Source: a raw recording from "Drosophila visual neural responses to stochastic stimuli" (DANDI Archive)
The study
The authors altered ion channel expression in single cell types of the fly motion-detection circuit and asked how the timing of excitatory and inhibitory inputs affects the speed tuning of direction-selective T4 (light-edge) and T5 (dark-edge) neurons.

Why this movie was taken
It is one of many recordings comparing manipulated flies with genetic controls, and was not chosen for what it shows. In this living female fly, RNAi targets the calcium channel cacophony in the amacrine cell CT1, which inhibits T4. T4 and T5 express GCaMP6f, brighter when calcium rises, imaged by two-photon (930 nm) in the optic lobe. Left: fluorescence, fixed contrast. Right: dF/F against each pixel's 25th percentile in this clip, black -37.3% to white +449.5%. The clip is raw frames 1-780 of 12762, four averaged per frame: 195 frames, 0-59.69 s at the stated 13 Hz (a 3 Hz header entry is taken to be an error). Averaging and smoothing hide fast events. The session included sine-wave gratings, but stimulus identity and times here are not stored. Horizontal stripes or uniform flicker are probably stray light; motion correction can leave margins and jumps. Scale and orientation are unknown.

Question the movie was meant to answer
How do T4 and T5 respond to visual stimuli when CT1's calcium channel is targeted?

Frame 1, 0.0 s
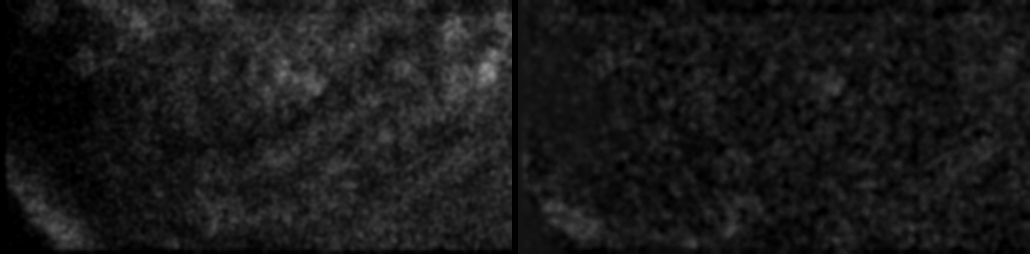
T4 and T5 are the fly's first direction-selective neurons for light and dark edges, and this frame catches most of them near rest. GCaMP6f fluorescence fills a broad, grainy neuropil, presumably their interwoven dendrites or axon terminals, but the layer cannot be identified. The brighter patches in raw fluorescence are mostly near their own baseline in dF/F, so they probably mark denser or better-labelled processes rather than active ones. A detached strip of tissue across the dark gap, and a few small spots near it, sit modestly above baseline, which could be weak residual calcium or slight tissue movement.

From other work, each T4 dendrite compares fast excitation from Mi1 and Tm3 with spatially offset inhibition, including delayed GABAergic input from Mi4, C3 and CT1. T5 does the equivalent with Tm cells and CT1. CT1 is a single giant amacrine cell whose terminals work almost independently in each visual column. Cacophony is the presynaptic calcium channel that triggers transmitter release, so its knockdown should weaken or retime CT1's inhibition, if effective. The experiment asks whether that changes which speeds drive T4 and T5. One quiet frame cannot show it, nor whether a stimulus is present.

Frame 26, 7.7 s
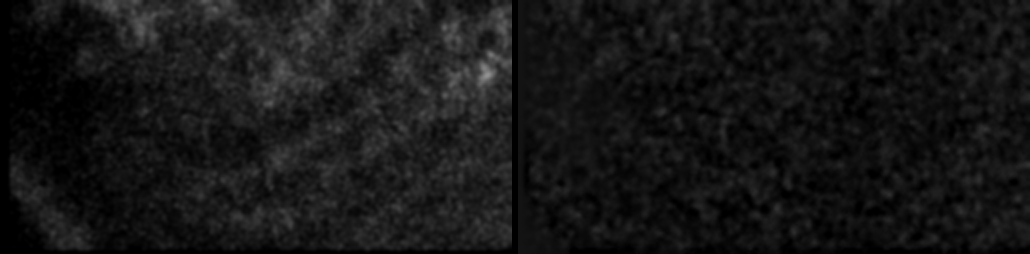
T4/T5 processes stay near rest apart from weak, local events. A small group in the middle of the neuropil rises to about 30% above baseline at 0.6-0.9 s, is still modestly raised at 2.5 s and has largely faded by 3.7 s. A single straight, thin process then stands out at 3.4 s and is faint by 3.7 s. GCaMP6f usually decays within about a second, so the thin process fits one brief calcium pulse and the patch's slower loss suggests repeated weak input. The patch changes shape between frames, however, so labelled processes drifting through the focal plane could produce part of this.

The detached strip returns to baseline by 1.2 s and stays there, which still fits either fading calcium or tissue movement.

In other work, a moving grating drives T4 and T5 across many visual columns. Nothing that broad appears here, so these events are more likely spontaneous activity or movement than grating responses. By 7.7 s the population is quiet, as it is in two control flies over the same seconds. If CT1's inhibition is weakened, that has not left these cells obviously overactive at rest, though dF/F would hide a steadily raised baseline.

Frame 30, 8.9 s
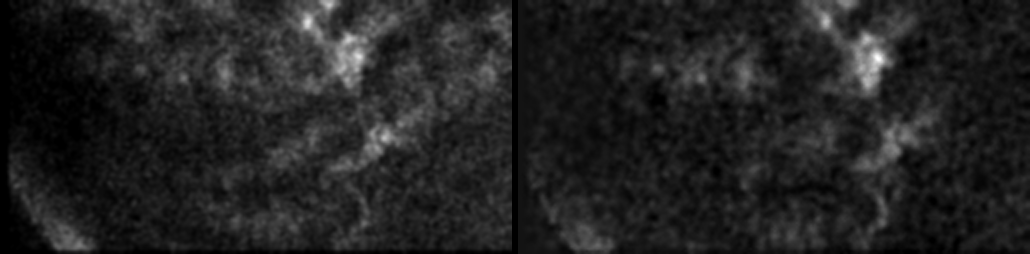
A subset of T4/T5 processes has gone from rest to strong calcium entry, the first large response in this clip. The population is still quiet at 8.3 s. By 8.6 s GCaMP6f rises in a forked cluster, and by 8.9 s that cluster is about three times its baseline. A second band, a thin winding process and a weaker patchy row have joined it. This continued climb and recruitment suggest ongoing depolarization rather than one brief calcium pulse.

Near-simultaneous activation of separate patches suggests a shared input, and it is almost certainly visual: two control flies also leave rest between about 8 and 9 s, which spontaneous bursts or chance focus shifts would not do in step. The detached strip brightens modestly in place, so it may carry part of the response. Many neighbours stay near rest, as expected if only some directions or visual columns are driven. The thin process may be a neurite linking active regions. Because control flies share this onset, it says nothing by itself about CT1.

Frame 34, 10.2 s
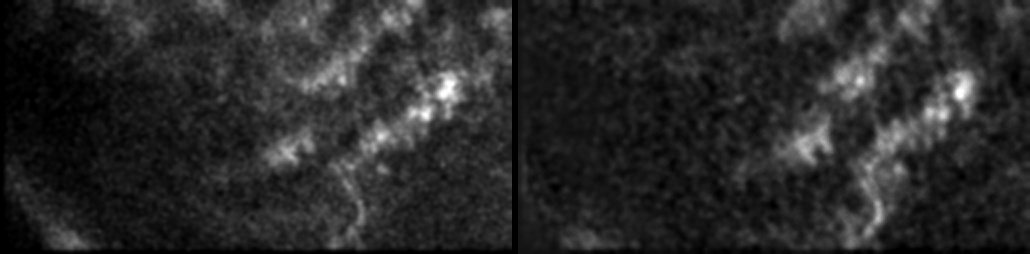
T4/T5 calcium activity now travels along the tissue instead of simply building up. In the band beside the winding neurite, GCaMP6f is strongest at the neurite end at 9.2 s. The peak then steps outward clump by clump, reaching the far end by 10.2 s, while the clumps behind dim but stay raised. Because T4/T5 arrays are retinotopic, this fits neighbouring visual columns being driven in turn, probably by a moving pattern, with the lingering signal reflecting slow GCaMP6f decay or continuing input.

Meanwhile, the forked cluster loses its early peak as activity shifts into a slanting band, a third patch turns on by 9.5 s, and the earlier patchy row fades. The roughly parallel bands could be separate neuropil layers, but this is a guess. The neurite stays in place, arguing against a large sideways shift, though changing fine structure leaves some focus drift possible. Without stimulus timing, the speed says nothing about CT1's role.

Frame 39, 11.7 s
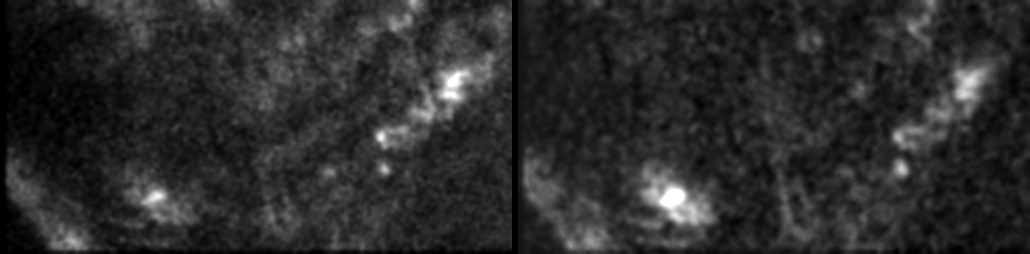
The active set of T4/T5 processes is changing again. The forked cluster and slanting band fade by 11.1 s, and the winding neurite, clear at 10.5 s, blurs at 10.8 s and is then largely lost. Calcium clearance during a lull in drive explains most of this, because two control flies dip at about 11 s too. The abrupt blurring of the neurite and the different fine processes that appear suggest that a small change in the imaged plane also contributes.

From 11.1 s the detached strip brightens strongly while keeping its position. Other flies show a similar brightening of corresponding tissue at nearly the same time, so it is more likely part of a driven response, or of movement evoked by the stimulus, than chance drift.

Near that strip, a cluster barely visible at 11.1 s rises over 11.4 and 11.7 s to the top of the dF/F range. Its climb fits strong calcium entry in newly driven columns, though a low local baseline inflates dF/F. The band beside the lost neurite stays bright at its far end, consistent with continuing input there, while its near end resolves into separate spots.

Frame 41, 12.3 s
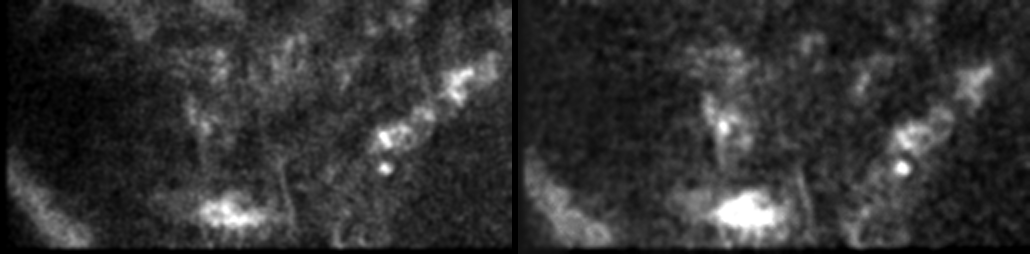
T4/T5 calcium activity near the detached strip is moving along the tissue edge, away from the strip. At 11.7 s GCaMP6f peaks in a compact spot. By 12.0 s that spot has lost most of its signal while a broad row beyond it is raised, and by 12.3 s the far part of the row is at the top of the dF/F range and the starting end is only slightly above baseline. This fits neighbouring retinotopic columns being driven in turn, probably by a moving pattern. The strip stays roughly in place from 12.0 to 12.3 s, so sideways sliding alone is unlikely to explain the later step.

The diagonal band and its nearby spot dim and blur together at 12.0 s, then sharpen, which looks more like motion or focus than a calcium dip. However, the band's near end is now brighter than at 11.7 s, so renewed input there is possible. A separate stalked cluster appears at 12.3 s, either newly active or newly in focus.

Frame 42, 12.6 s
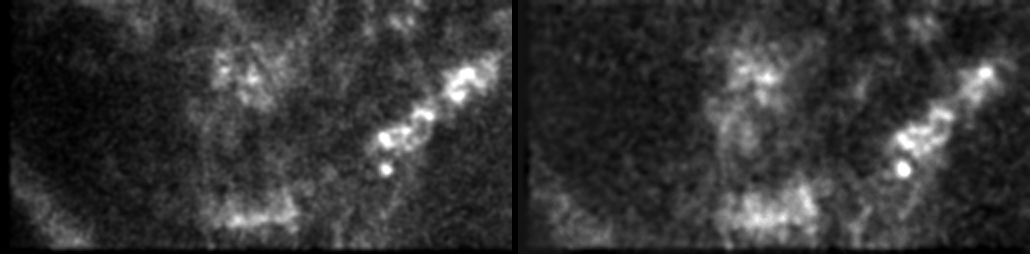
T4/T5 recruitment reaches its widest extent so far: the area raised by more than 80% has roughly doubled since 11.7 s, to about 30% of the neuropil. The row along the tissue edge has itself passed its peak, while input to the diagonal band continues or strengthens. The row falls from the top of the dF/F range to a broader, moderate signal, and its end farthest from the detached strip is now raised beside the thin neurite seen at 12.3 s. That extends the outward progression and fits calcium clearing behind a newly driven group of columns. Losing so much GCaMP6f signal in 0.3 s is fast, however, so a focus change may contribute; the detached strip fades at the same moment, but its calcium may be falling too.

The diagonal band and its nearby spot stay in place while the middle of the band brightens and links the two ends, better explained by calcium entry than by sideways sliding. The stalked cluster dims as processes beyond it brighten, away from the edge row. This could be another shift in active columns, but a changed plane could do the same, so its appearance at 12.3 s remains weak evidence for a response.

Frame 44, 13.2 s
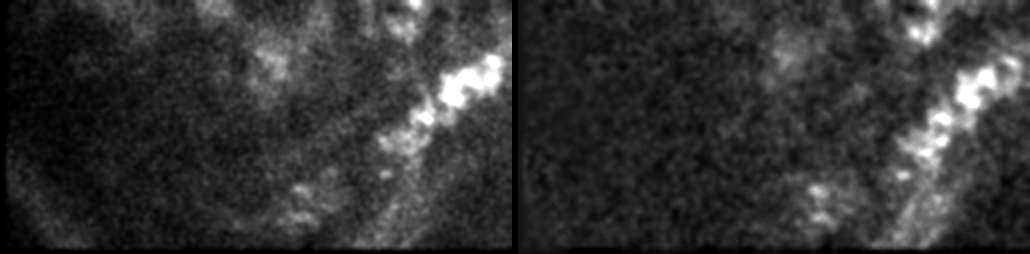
T4/T5 activity is now shifting along several parts of the neuropil at once. In the edge row, the side nearest the detached strip falls almost to baseline by 12.9 s while GCaMP6f concentrates in a far-end cluster, which shrinks to two spots by 13.2 s. In the diagonal band, the peak moves away from its nearby isolated spot: the outer half climbs to the top of the dF/F range as the spot and near end dim. A patch beyond the band's outer half also rises, while the stalked cluster fades.

These shifts run broadly the same way across the tissue, as expected if a moving pattern drives neighbouring retinotopic columns in turn, with calcium clearing behind it. The isolated spot barely moves, arguing against sideways sliding. Still, a diffuse streak appearing below the diagonal band could reflect a focus change. A control fly carrying the RNAi transgene without a target cell type shows a similar sweep along its tissue edge over the same seconds, so neither the progression nor its speed can be credited to CT1's manipulation.

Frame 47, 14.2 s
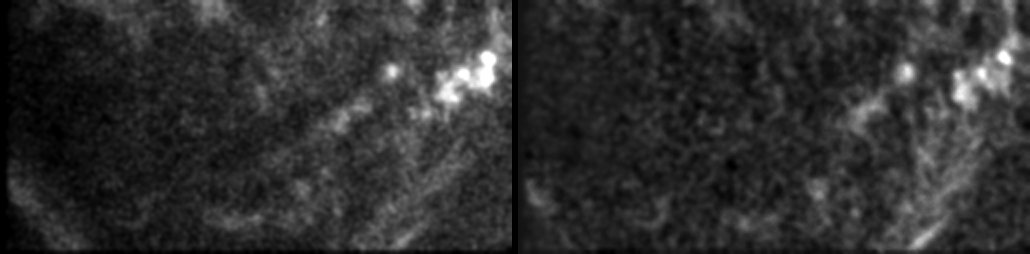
T4/T5 calcium activity in the diagonal band continues its outward retreat, while a separate group of processes switches on. GCaMP6f signal drops first at the band's near end, by 13.8 s, then in the middle clumps between 13.8 and 14.2 s, leaving a compact spot near the far tip brightest. That order fits calcium clearing behind a moving drive across neighbouring columns. The edge row's last two spots and the patch beyond the band also fade.

Inward of the band, a new spot is faint at 13.5 s and compact and bright by 14.2 s, when a short row beside it also rises. This could be the next part of a moving pattern reaching other columns, but it could also be a different layer.

The near end's early loss is weaker evidence, because thin processes emerge there at 13.5 s and the streak below turns fibrous, suggesting a changed plane. The later dimming is stronger: the outer clumps keep their positions while neighbouring processes brighten, so opposing calcium changes explain it better than sliding.

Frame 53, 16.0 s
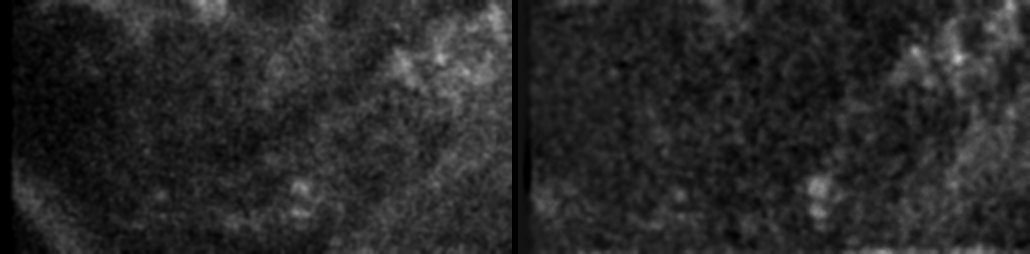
The T4/T5 population returns toward rest, and the large response that began near 8.6 s largely ends. In the outer half of the diagonal band, GCaMP6f falls to about half between 13.8 and 14.5 s and to about a fifth by 16.0 s. Raw fluorescence above its baseline and dF/F fall in proportion and at roughly the usual GCaMP6f rate, so calcium clearance explains the loss. The compact spot that appeared by 14.2 s and the row beside it fade too, as expected when input stops. An elongated process beyond the band's tip brightens around 14.8-15.1 s, then weakens, which could be the last outward step of the moving drive.

A focus change accompanies this. The fibrous streak broadens, is strongest near 14.8 s and persists until 15.4 s before becoming diffuse, with no clump-by-clump progression, so it is probably tissue entering the plane.

By 16.0 s, a small pair of spots in the quiet neuropil has strengthened modestly, and weak spots return near the compact spot's former position. These could be local input or refocusing.

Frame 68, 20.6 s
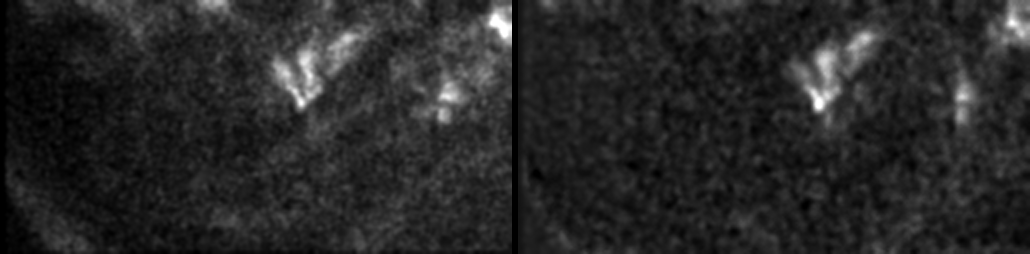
A new, more sustained T4/T5 response builds after the population reaches near rest at 16.6 s. A forked cluster, faint at 17.5 s, is strongly active by 18.5 s. It lies beside the forked cluster that fired near 8.6 s rather than on it, so largely different processes are probably driven. Its branches converge on a point, suggesting processes of one or a few neighbouring cells. GCaMP6f stays high there from about 17.8 s and is strongest at the convergence point at 20.6 s. Because GCaMP6f usually decays within about a second, calcium entry is probably continuing or repeated.

The cluster blurs at 19.1 s and sharpens by 19.7 s, so focus wobble probably explains that dip and some of the outer branch's recovery. Steady positions of the cluster and tissue margin argue against sideways sliding. A far-edge cluster turns on by 19.7 s and a short column in the outer part of the diagonal band by 20.6 s, probably newly driven columns, while the small pair of spots fades. Unlike the earlier travelling activity, the fork's signal stays in place, so a moving pattern is not evident here.

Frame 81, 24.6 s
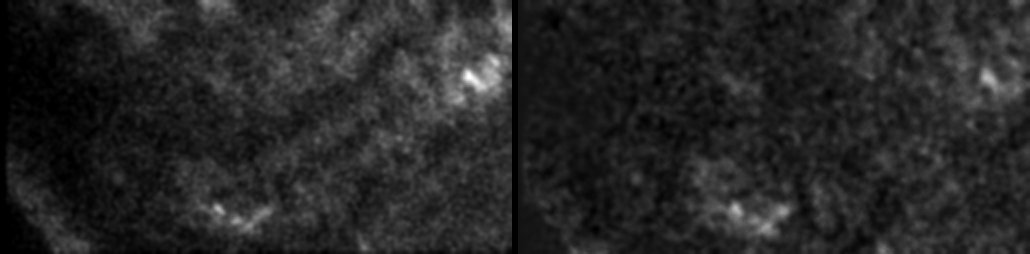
The T4/T5 fork loses its sustained drive, and its calcium clears in about a second. GCaMP6f falls sharply by 21.2 s and is almost gone by 21.8 s, lasting longest at the convergence point. That fits normal GCaMP6f decay after input stops. The fork's outline remains faintly visible in raw fluorescence as dF/F falls, so calcium clearance explains the loss better than sideways sliding. At 22.8 s, patches near the fork and a ring-like group deeper in the neuropil rise together but mostly weaken by 23.4 s; the neuropil texture changes then too, so focus drift may contribute.

Activity then travels along the tissue edge again. A compact, tailed spot near the detached strip peaks at 23.7 s and is nearly gone by 24.3 s, as a site farther along the edge rises. By 24.6 s the drive has reached the same edge row that fired near 12.3 s, moving in the same direction, away from the strip. A moving pattern has probably crossed these columns a second time, more weakly. The outer part of the diagonal band also strengthens by 24.3 s. Two control flies become active around 24 s as well, which favours visual drive over spontaneous firing and leaves CT1's effect unread.

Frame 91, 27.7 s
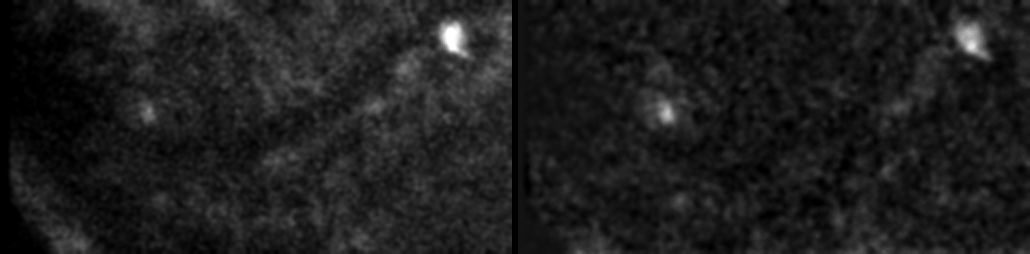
T4/T5 activity passes briefly through several parts of the neuropil, then narrows to one compact site. The edge row peaks at 24.9 s, with its strongest point still moving away from the detached strip, and fades by 25.2 s, as a spot in the middle of the neuropil and a branched cluster beyond it rise. The active area peaks near 25.2 s at about a tenth of the neuropil, then falls to about a third of that by 27.1 s. Knockdown and control flies have a bout at about the same time, so shared visual input is more likely than spontaneous firing. The spot gives way to a broader patch at 25.5 s, then mostly fades, consistent with small groups of columns receiving short inputs.

From 25.8 to 27.4 s, thin parallel processes appear below a long diagonal layer. They are probably neurites brought into the imaged plane, since they appear together without progressive filling. They are gone by 27.7 s, so part of the layer's brightening may also be focus drift.

A clump at the layer's outer end is stronger evidence for calcium entry: it stays in place from 26.8 s and brightens sharply by 27.4-27.7 s while its neighbours dim. A separate spot also turns on in the dim neuropil, perhaps other driven columns or spontaneous activity. CT1's role remains unreadable.

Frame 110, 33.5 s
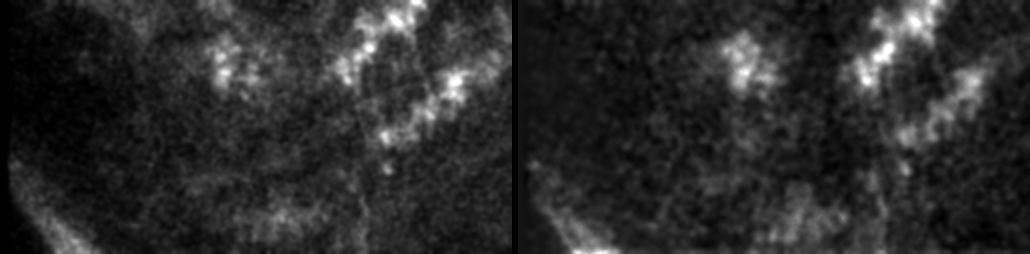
T4/T5 activity changes from slow, local responses to a strong response across several groups of processes. The outer-end clump halves by 28.0 s, close to usual GCaMP6f decay, but stays weakly raised until about 29.5 s, so some input probably continued; it is gone by 30.8 s. Meanwhile the spot in the dim neuropil gives way to a broader patch, and the edge row switches on. The patch peaks around 30.8-31.7 s, while the row's signal spreads away from the detached strip. Both weaken by 32.6 s, consistent with sustained drive to a few neighbouring columns that then stops. Control flies and other knockdown flies are almost silent in these seconds, so this drive is particular to this fly or its imaged columns.

At 33.2 s the band farther from the isolated spot switches on, with a weaker rise in a separate cluster; the second, roughly parallel band follows by 33.5 s. Other flies, control and knockdown, respond within about a second, so the input is probably visual, reaching the two bands in sequence. The detached strip also brightens, but it does so in other flies too, so it need not mean focus drift. The bands and winding process recall the 8.9 s response only partly: here the diagonal band lights along most of its length rather than first at the neurite end.

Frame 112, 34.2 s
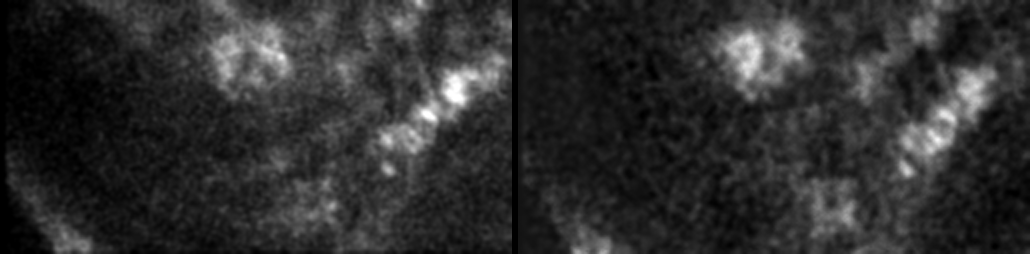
The two T4/T5 bands continue to peak at different times: one loses its drive while the other gains it. GCaMP6f in the band farther from the isolated spot falls from its 33.5 s peak to about half by 34.2 s. The band beside the spot climbs along its whole length by 33.8 s and largely holds that level, while the spot itself peaks and then begins to fade. Because both bands keep their positions while changing in opposite directions, calcium clearance in one and continuing entry in the other fit better than sideways sliding. This makes it unlikely that they are branches of the same columns; they more likely contain different columns or direction groups driven at different phases of a stimulus. In other work, T4/T5 axons with different preferred directions end in four separate lobula plate layers [PMC6361130], and the bands could be two of these, although the tissue here is not identified.

The separate cluster stays active and spreads toward the bands, becoming ring-like by 34.2 s, probably as neighbouring processes are recruited. The active area now reaches more than a fifth of the neuropil, the widest recruitment since the 12.6 s response. The thin winding process disappears, so focus drift may shape some of the fading.

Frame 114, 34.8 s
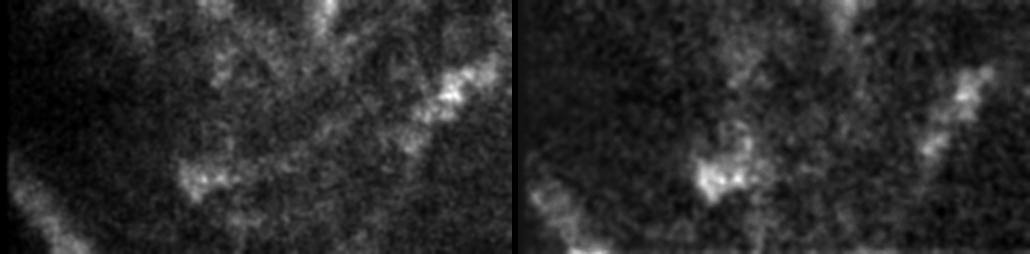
T4/T5 activity passes from one group of processes to another deeper in the neuropil. The ring-like cluster loses more than a third of its GCaMP6f signal by 34.5 s and about 60% by 34.8 s, a normal rate of calcium clearance once input stops. Over the same frames, a previously quiet patch switches on, then intensifies and extends away from the diagonal band. This probably reflects calcium entry into newly driven columns, although the gap between the two groups does not fill in, so a continuous travelling response is not shown.

The diagonal band loses signal first in its isolated spot and near end, while its outer half stays active, much like the outward retreat at 13-14 s. That modestly supports a recurring moving drive.

The bright outer clumps barely move, arguing against sideways sliding. The detached strip brightens again at 34.8 s, as corresponding tissue does in other flies at about this time, so it is weak evidence for a focus change. CT1's contribution remains unreadable.

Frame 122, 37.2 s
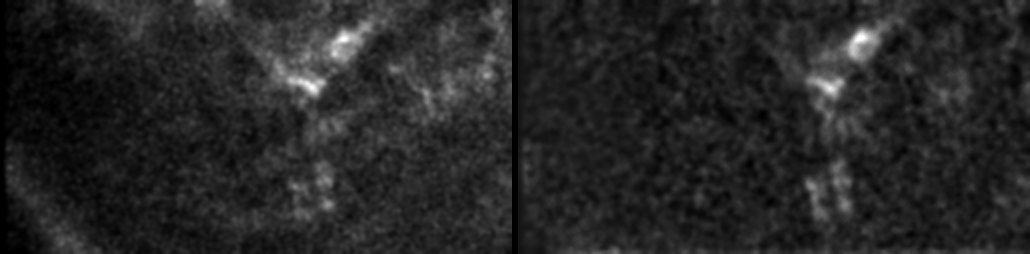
The T4/T5 response seen at 34.8 s ends, and a different set of processes becomes active. By 35.1 s the deep patch has lost about half of its signal while a spot farther from the diagonal band brightens, peaking at 35.4 s, which suggests one more outward step. The patch is nearly gone by 35.7 s and the band is down to about a fifth of its peak by 36 s, as expected when input stops and calcium is cleared.

Near the upper tissue margin, a compact process holds its GCaMP6f signal from 35.7 s and, after a dip at 36.6 s, brightens by 37.2 s, outlasting usual GCaMP6f decay, so calcium entry probably continues or repeats. A bright junction joins it, faint at 36.9 s and strong at 37.2 s. Below, a diffuse patch at 36.3 s resolves into two short parallel rows, perhaps neighbouring columns. The fork-and-column pattern lies close to the 20.6 s response, so the same cells may be driven again.

The rows' sharpening after 36.3 s suggests some focus drift, which may exaggerate the late changes.

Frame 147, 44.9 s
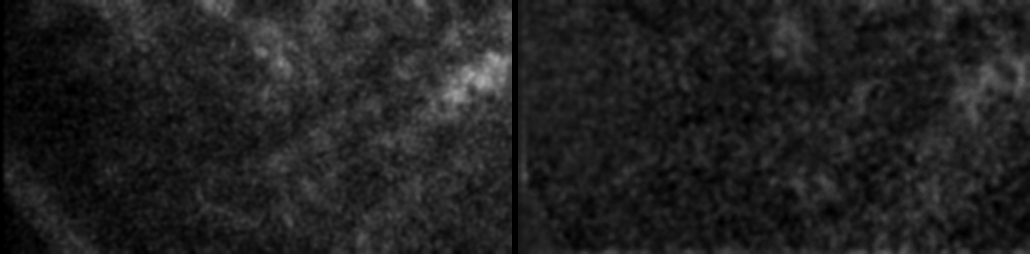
The T4/T5 fork holds its drive longest at the junction, then the population falls back toward rest. The compact upper process and the two parallel rows lose most of their GCaMP6f signal by 38.5 s, while the junction peaks near 38 s and stays strong at 39.7 s. That outlasts usual GCaMP6f decay, so calcium entry there probably continues or repeats. It then falls by about two thirds between 39.7 and 40.3 s. Most of this loss comes before new fine processes and a fibrous streak appear at 40.6-41.2 s, so calcium clearance after input stops explains it better than the later change of plane. The 20.6 s fork also faded last at its convergence point, close to this junction, modestly supporting the same cells being driven again.

The outer clump of the diagonal band then brightens from about 41.5 s, peaks near 42.5 s and is still raised at 44.9 s. Its raw fluorescence and dF/F weaken together, so this is probably tapering or repeated input rather than bright baseline. Control flies and other knockdown flies are almost silent between 41.5 and 44.9 s, so this local response is particular to this fly or its imaged columns.

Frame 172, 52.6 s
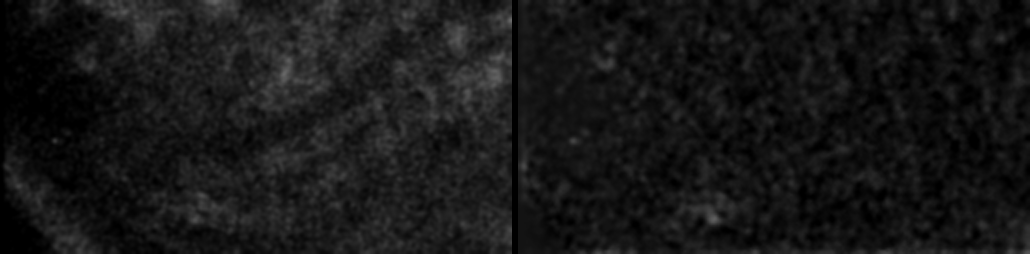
T4/T5 activity rises again across several groups of processes, peaks at 46.8-47.1 s, narrows to two compact sites, then stops. A branched cluster in the outer part of the neuropil is active by 46.2 s. By 46.8 s a compact process nearer the middle is strongest, at more than three times its baseline, with clumps along the long diagonal layer and a patch beyond the layer's inner end. About a sixth of the neuropil is then active, and all these sites decline over the next second, as expected from calcium clearance. Another knockdown fly and a control fly have a bout at about the same time, so shared visual input is likely. Thin processes and a streak of tissue appear too, so a plane change probably adds to the rise.

By 48.6 s the central signal is weak and spread along the long diagonal layer. From 49.2 s two spots joined by a thin process turn on and stay strong until 50.2 s; they are probably swellings of one or a few neighbouring cells. They fade over the next second and are gone by 51.4 s, compatible with GCaMP6f decay.

The population is near rest at 52.6 s, with a weak patch near the tissue edge. Small spots in the dark gap reappear without broad activity, favouring tissue movement for the similar spots at 0 s.

